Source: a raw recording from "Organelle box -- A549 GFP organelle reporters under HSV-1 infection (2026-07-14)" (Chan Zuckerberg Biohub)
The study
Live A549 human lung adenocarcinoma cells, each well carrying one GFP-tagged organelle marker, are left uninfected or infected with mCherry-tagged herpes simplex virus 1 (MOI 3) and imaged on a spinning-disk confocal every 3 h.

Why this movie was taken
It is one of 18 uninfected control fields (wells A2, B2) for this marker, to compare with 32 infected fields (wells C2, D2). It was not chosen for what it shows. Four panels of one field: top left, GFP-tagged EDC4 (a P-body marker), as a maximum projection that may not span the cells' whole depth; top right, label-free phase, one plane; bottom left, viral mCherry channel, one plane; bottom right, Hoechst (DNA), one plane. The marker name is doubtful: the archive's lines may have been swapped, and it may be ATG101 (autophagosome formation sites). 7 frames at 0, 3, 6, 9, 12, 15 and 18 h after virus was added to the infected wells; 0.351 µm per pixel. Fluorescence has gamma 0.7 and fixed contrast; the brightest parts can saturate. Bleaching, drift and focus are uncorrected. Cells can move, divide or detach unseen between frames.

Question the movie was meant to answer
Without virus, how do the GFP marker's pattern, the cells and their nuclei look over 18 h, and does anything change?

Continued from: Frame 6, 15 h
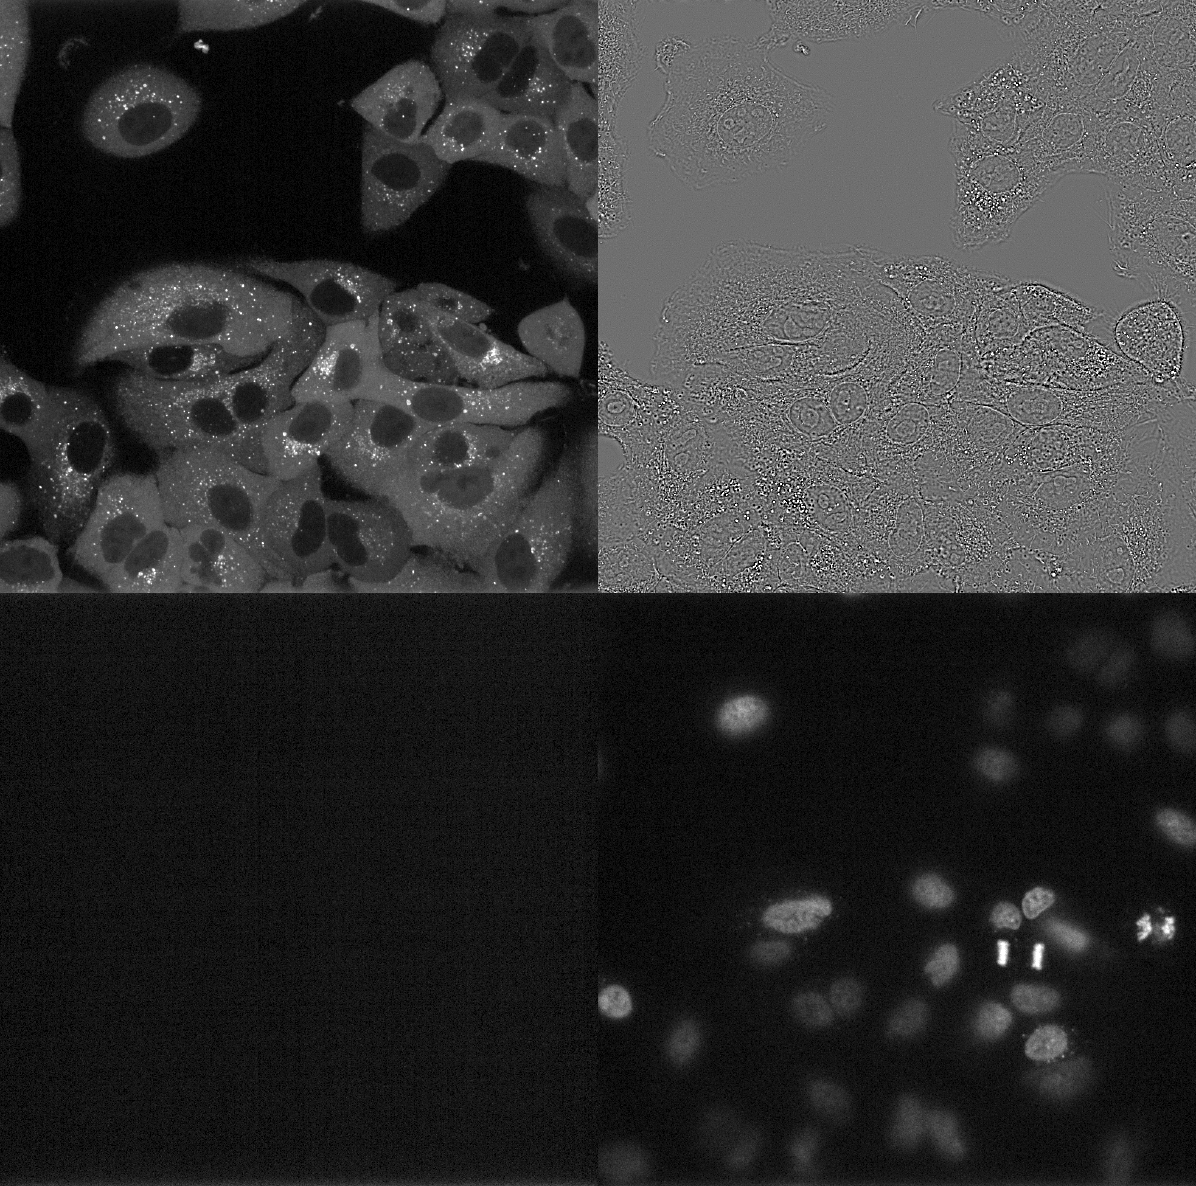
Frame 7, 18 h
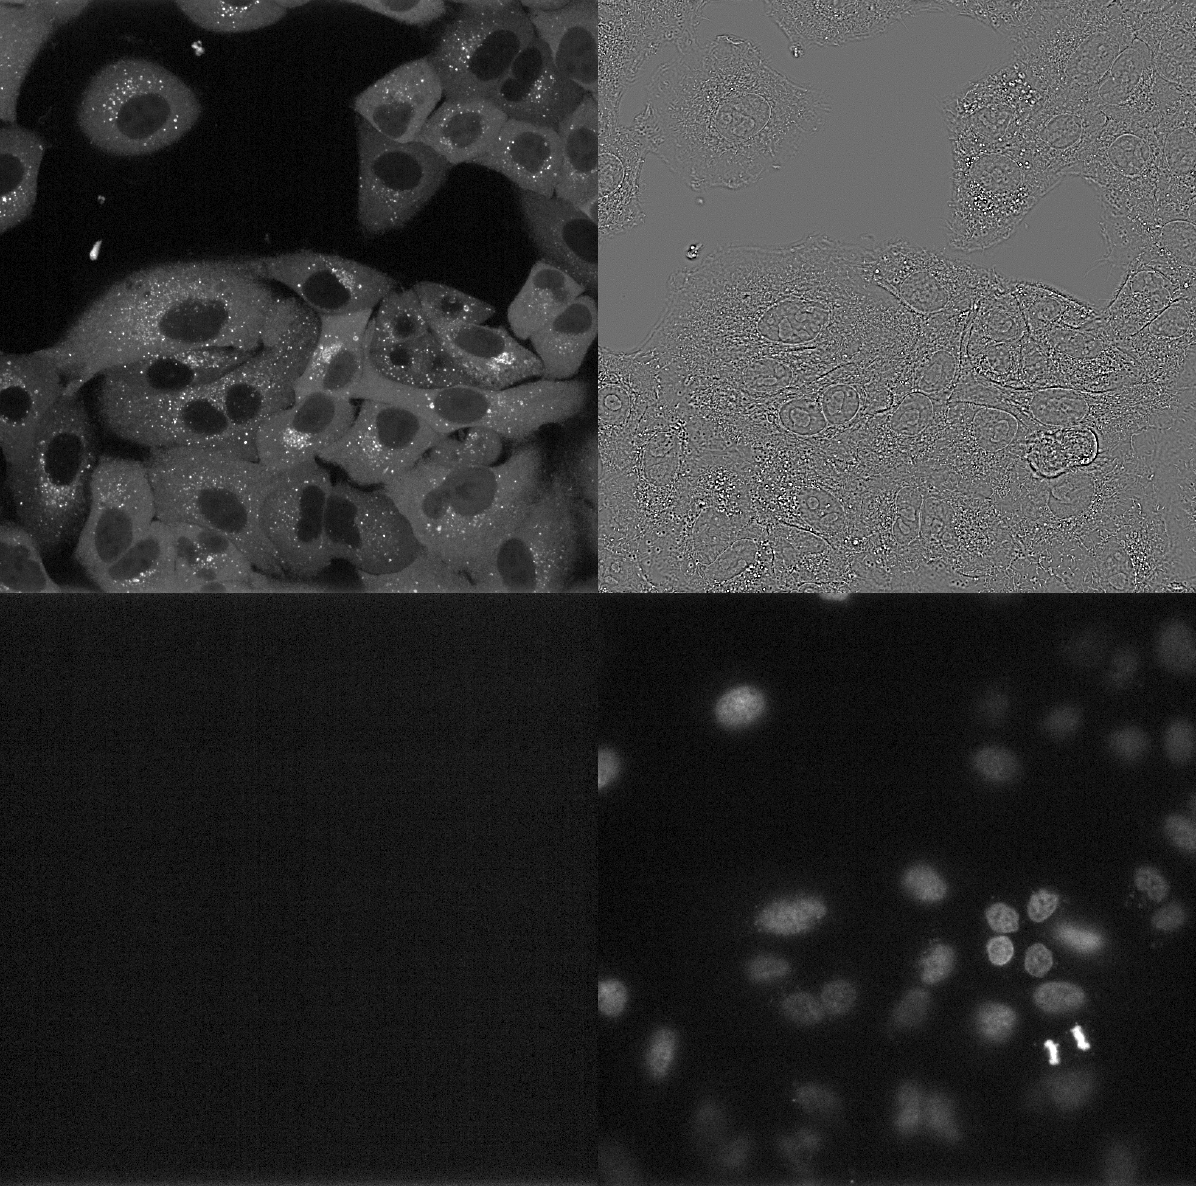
The uninfected culture keeps dividing, and both anaphase cells from 15 h have returned to interphase. The orderly one left two small, round nuclei beside the two similarly small daughters of the earlier unseen division, with distinct puncta around them. At the island's edge, the ragged division produced two flattened, adjoining cells. One has a single smooth nucleus; the other's is notched into two lobes with small Hoechst specks beside it, so the chromatin abnormality partly persists although division and spreading were not blocked. Small puncta have returned in both, still dim.

Just below, the cell with a round nucleus and dense puncta has rounded up on its neighbours and is in anaphase. Clear puncta over it have halved, from about 14 to 7, and the brightest have dimmed by almost half, but they are still grouped, suggesting that dispersal can be incomplete, although projected neighbours may contribute. The formerly bridged pair's nuclei are close again, with a thin seam between them, still favouring two daughters.

The large cell extends its margin toward the neighbouring cells. Across 18 h without virus, the juxtanuclear clusters largely persist, nuclei change mainly through division, and mCherry stays empty. The field's puncta number stays near 1,100–1,200 while cells come to cover two-thirds of the field, so puncta become sparser per area rather than being lost. These patterns do not settle the marker's identity.

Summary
These A549 cells divide their GFP marker between a soluble cytoplasmic pool and puncta, often clustered beside the nucleus. The puncta are P-bodies if it is EDC4, or autophagosome initiation sites if ATG101. From 0 to 18 h the cells spread, moved and proliferated, their cover rising from about half to two-thirds of the field. Several rounded, blebbing cells flattened by 3–6 h, so blebbing was often reversible; other condensed cells disappeared, probably by death and detachment.

Anaphase or later division was visible at 0, 9, 15 and 18 h, and at least three more divisions probably passed unseen between 9 and 12 h. At 9 h one division had a chromatin bridge and another apparently lagging chromatin; at 15 h a cell with several unequal nuclei divided raggedly. All three returned to interphase by the next frame, some with misshapen nuclei. Puncta behaved differently between mitoses: they nearly vanished in the upper anaphase cell at 9 h (about 26 to 4, then 24) and the ragged one at 15 h, but distinct puncta lay over the 0 h and 18 h anaphase cells, although projected neighbours may contribute. Mitotic regulation probably disperses them reversibly where they fell. Non-dividing cells largely kept their clusters.

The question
The movie partly answers it. Without virus, the marker stays in diffuse cytoplasm and puncta, juxtanuclear clusters largely persist, and nuclei mostly keep excluding it. The field's total puncta number stays near 1,100–1,200, while density falls from about 51 to 41 per 1,000 µm² as cells spread. Individual cells do change: puncta become more scattered as the large cell spreads (0–6 h), and drop in some mitoses (9, 15 and partly 18 h). Nuclei change mainly through division. mCherry stays empty throughout, whereas it is clear by 9 h in an infected field shown at the same contrast. Infected fields should therefore be compared with interphase cells, not with mitotic or rounded ones.

Diffuse marker dims by about a quarter, but bleaching, spreading and focus are uncorrected, and one of two other control fields does not dim, so this is not a reliable biological trend. One field with 3 h gaps cannot give the usual variability. The pattern leans away from P-bodies without proving ATG101: an isolated cell holds about 43–54 puncta, against 4–7 EDC4-stained P-bodies per interphase U2OS cell [PMC3534667], and rare puncta are rings about 2 µm across. Tagging, expression level and cell type could also raise the count.

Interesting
1. Cells with lobed or multiple nuclei still divide. By 18 h the 15 h ragged anaphase had left one cell with a smooth nucleus and one with a notched, two-lobed nucleus and Hoechst specks, so division may gather scattered chromatin only partly while leaving chromosome imbalance. I am confident of the division, not of chromosome content. Faster 3D imaging of labelled histone and centromeres, followed by chromosome FISH, would test it.

2. Puncta loss in mitosis varies. They nearly vanish in the upper anaphase cell at 9 h, yet grouped puncta lie over the dividing cells at 0 and 18 h. Mitotic stage or incomplete dispersal could explain this, as could projected neighbours, so confidence in the cause is low. Complete persistence would be unexpected for P-bodies [PMC3534667] and for autophagy initiation [PMC7138195]. Minute-scale z-stacks, with DDX6 for P-bodies and ULK1 or WIPI2 for autophagy, would test both dispersal and identity.

3. Small Hoechst specks surround some nuclei, including the large cell's at 9 h. They could be mitochondrial DNA, dye in lysosomes, nuclear fragments or mycoplasma. I am fairly sure they are present, but not what they are. Mycoplasma PCR and co-staining for mitochondria, lysosomes and lamin would separate these.

